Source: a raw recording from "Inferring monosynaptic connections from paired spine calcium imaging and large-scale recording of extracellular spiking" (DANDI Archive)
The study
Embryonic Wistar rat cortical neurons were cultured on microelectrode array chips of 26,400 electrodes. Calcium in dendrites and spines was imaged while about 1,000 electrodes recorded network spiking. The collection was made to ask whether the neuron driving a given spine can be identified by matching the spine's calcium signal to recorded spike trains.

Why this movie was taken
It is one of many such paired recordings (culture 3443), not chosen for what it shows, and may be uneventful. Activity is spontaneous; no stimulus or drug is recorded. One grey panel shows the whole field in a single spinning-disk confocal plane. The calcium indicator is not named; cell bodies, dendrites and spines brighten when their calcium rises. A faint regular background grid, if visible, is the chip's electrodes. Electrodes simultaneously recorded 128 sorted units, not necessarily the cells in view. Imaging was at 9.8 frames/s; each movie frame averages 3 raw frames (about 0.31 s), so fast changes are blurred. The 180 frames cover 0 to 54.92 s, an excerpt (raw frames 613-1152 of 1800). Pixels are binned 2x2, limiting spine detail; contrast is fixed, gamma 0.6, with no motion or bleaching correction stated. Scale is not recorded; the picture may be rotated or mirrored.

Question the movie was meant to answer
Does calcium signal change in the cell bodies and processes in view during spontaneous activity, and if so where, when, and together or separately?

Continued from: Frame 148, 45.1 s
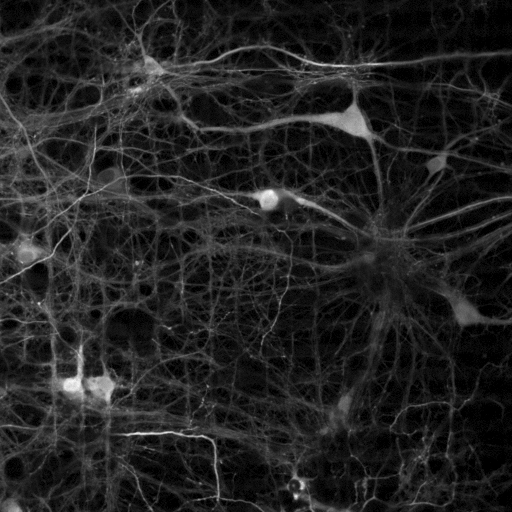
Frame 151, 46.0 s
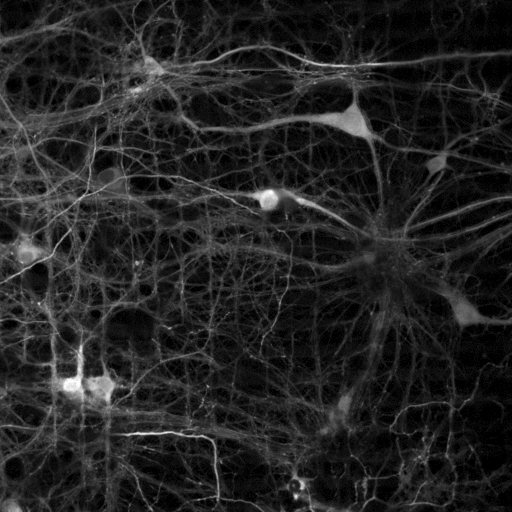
A still smaller, early event interrupts recovery: the network has fired weakly again at about 45.7 s, only about 1.2 s after the last burst's onset. Calcium keeps falling through 45.4 s. It then rises in the brighter paired neuron's thick dendrite, the arching branch and the one skirting the large dark gap. By 46.0 s the mesh is fading, while both paired somata and the left-edge neuron still edge upward, as slower somata would.

Unlike the solo event at 35.6 s, this one is shared. The left-edge neuron's cytoplasm brightens around a dimmer nucleus, marking fresh entry, and the second paired neuron, the round cell and the neuron below the hub rise too, with the triangular neuron slightly. The multipolar neuron changes little, and the mesh rises by less than a quarter. The network probably recruited fewer neurons, or fewer spikes in each, because synapses had not recovered; the averaging hides who fired first.

The process crossing toward the round cell rises by about 15% with this event, so it joins weak events as well.

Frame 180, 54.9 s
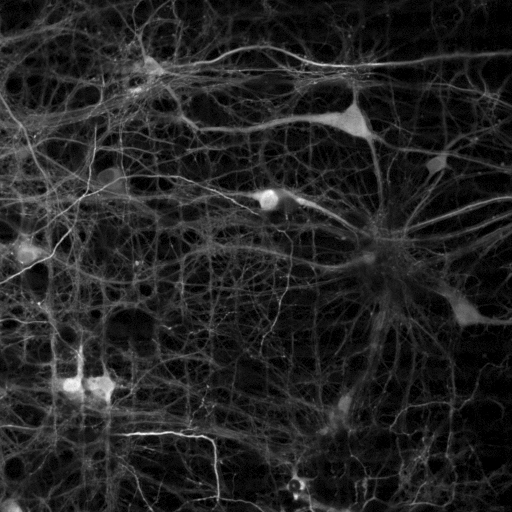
The network is still cycling at the end of the recording, with another burst already in decline. After the weak 45.7 s event it paused for about 2.5 s, then burst at 48.5, 50.3 and 52.5 s. Neurons clear that last load from 52.8 s to a low near 53.7-54.0 s. Then, within one frame, calcium jumps at 54.3 s through the dendrite and axon mesh and in the paired, round and left-edge neurons. The brighter paired neuron moves first again: at 54.0 s its soma, thick dendrite and thin branches rise modestly while its partner and the left-edge neuron still fall, and it also rose alone just before the 52.5 s burst. Unlike the partial event near 45.7 s, the 54.3 s burst spreads widely, probably because synapses had recovered further.

The mesh begins to fade by 54.6 s while the paired and round somata still climb, and by 54.9 s all are falling. The left-edge nucleus goes from a dim disc to slightly brighter than its cytoplasm, so the nuclear lag persists.

The triangular neuron rises by about 30% with this burst, and the process crossing toward the round cell rises and falls with it. Overall, most calcium changes here are shared bursts, with the brighter paired neuron the one cell clearly active on its own.

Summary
These rat cortical neurons behave as one recurrently excited network that fires in short, shared bursts: 26 bursts, roughly every two seconds (peaks usually 1.5-2.5 s apart), plus a partial event near 45.7 s. Each of these 27 begins within one frame of a listed peak in the electrode recording, and larger calcium events tend to come with more spikes (rank correlation 0.64). Calcium jumps within one or two frames through the dendrite and axon mesh and in nearly every labelled cell, probably through channels opened by spikes. It falls quickly in thin processes, more slowly in somata and last in nuclei. Synaptic depression and slower adaptation are thought to end such bursts in cortical cultures [PMC3795681], with recovery allowing the next.

Burst strength varies: the events near 3, 16, 32, 40.8, 44.8, 48.5 and 54.3 s are weaker, 44.8 s markedly so. The brighter paired neuron also fires alone, for example at 8.0, 12.9, 22.7, 28.8 and 35.6 s. The mesh returns to the same level throughout. Resting levels of several somata drift down by 20-25%, and focus shift or bleaching cannot be excluded. Cycling continues to the end.

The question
Yes, calcium changes during spontaneous activity, mostly together. The movie answers this clearly for somata and larger processes. Shared rises are plain at 0.9-1.2, 11.4-11.7, 34.4, 36.2, 38.4, 42.3 and 54.3 s, with quieter moments such as 42.0 s between. The triangular neuron and the neuron beyond the hub take part too, rising by about half. The thin bright processes, including the one crossing toward the round cell, rise with every burst and then fade more slowly than the mesh. Only the small neuron above the hub changes little, by about a tenth. Clearly separate activity occurs in one cell, the brighter paired neuron, together with its dendrite and branches.

It answers only partly for order and origin, because 0.31 s averaging hides who leads within a burst, and that neuron's soma reaches the display ceiling in bursts. Spine-specific signals were not resolved, so nothing here identifies a presynaptic partner.

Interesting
1. The brighter paired neuron may be an early participant. It rises alone in the frame just before 7 of the 26 bursts (at 4.6, 17.2, 19.0, 25.2, 27.0, 40.2 and 54.0 s), against 8 of 90 other quiet frames (p about 0.04, with a threshold chosen afterwards). Neurons that consistently fire first are known in cultured cortical networks [PMC3704672]. But most of its solo rises come about 1.5 s after the last burst began, so it may simply recover first, and many bursts have no lead. Confidence is low to moderate. Matching its raw-rate trace to a sorted unit, then stimulating or silencing it, would test this.

2. Burst size may set the next pause. The weak 44.5 s burst was followed after only 1.2 s by a partial event. Across all 26 intervals larger events tend to precede longer pauses, but weakly (rank correlation 0.35, p about 0.08). Partial depletion of synaptic resources could explain it. The full recording and electrode data would test it.

3. Nuclear signal lags cytoplasm, most clearly in the left-edge neuron: two frames after a burst peak its nucleus keeps about half of its rise and its cytoplasm about a fifth. I am confident of the lag and unsure of its cause, since in hippocampal neurons the envelope adds no measurable delay [PMC1950097]; diffusion, nuclear buffering and the lack of pumps inside the nucleus are candidates. It could smooth bursts for calcium-dependent transcription. Nuclear-targeted indicators would test it.

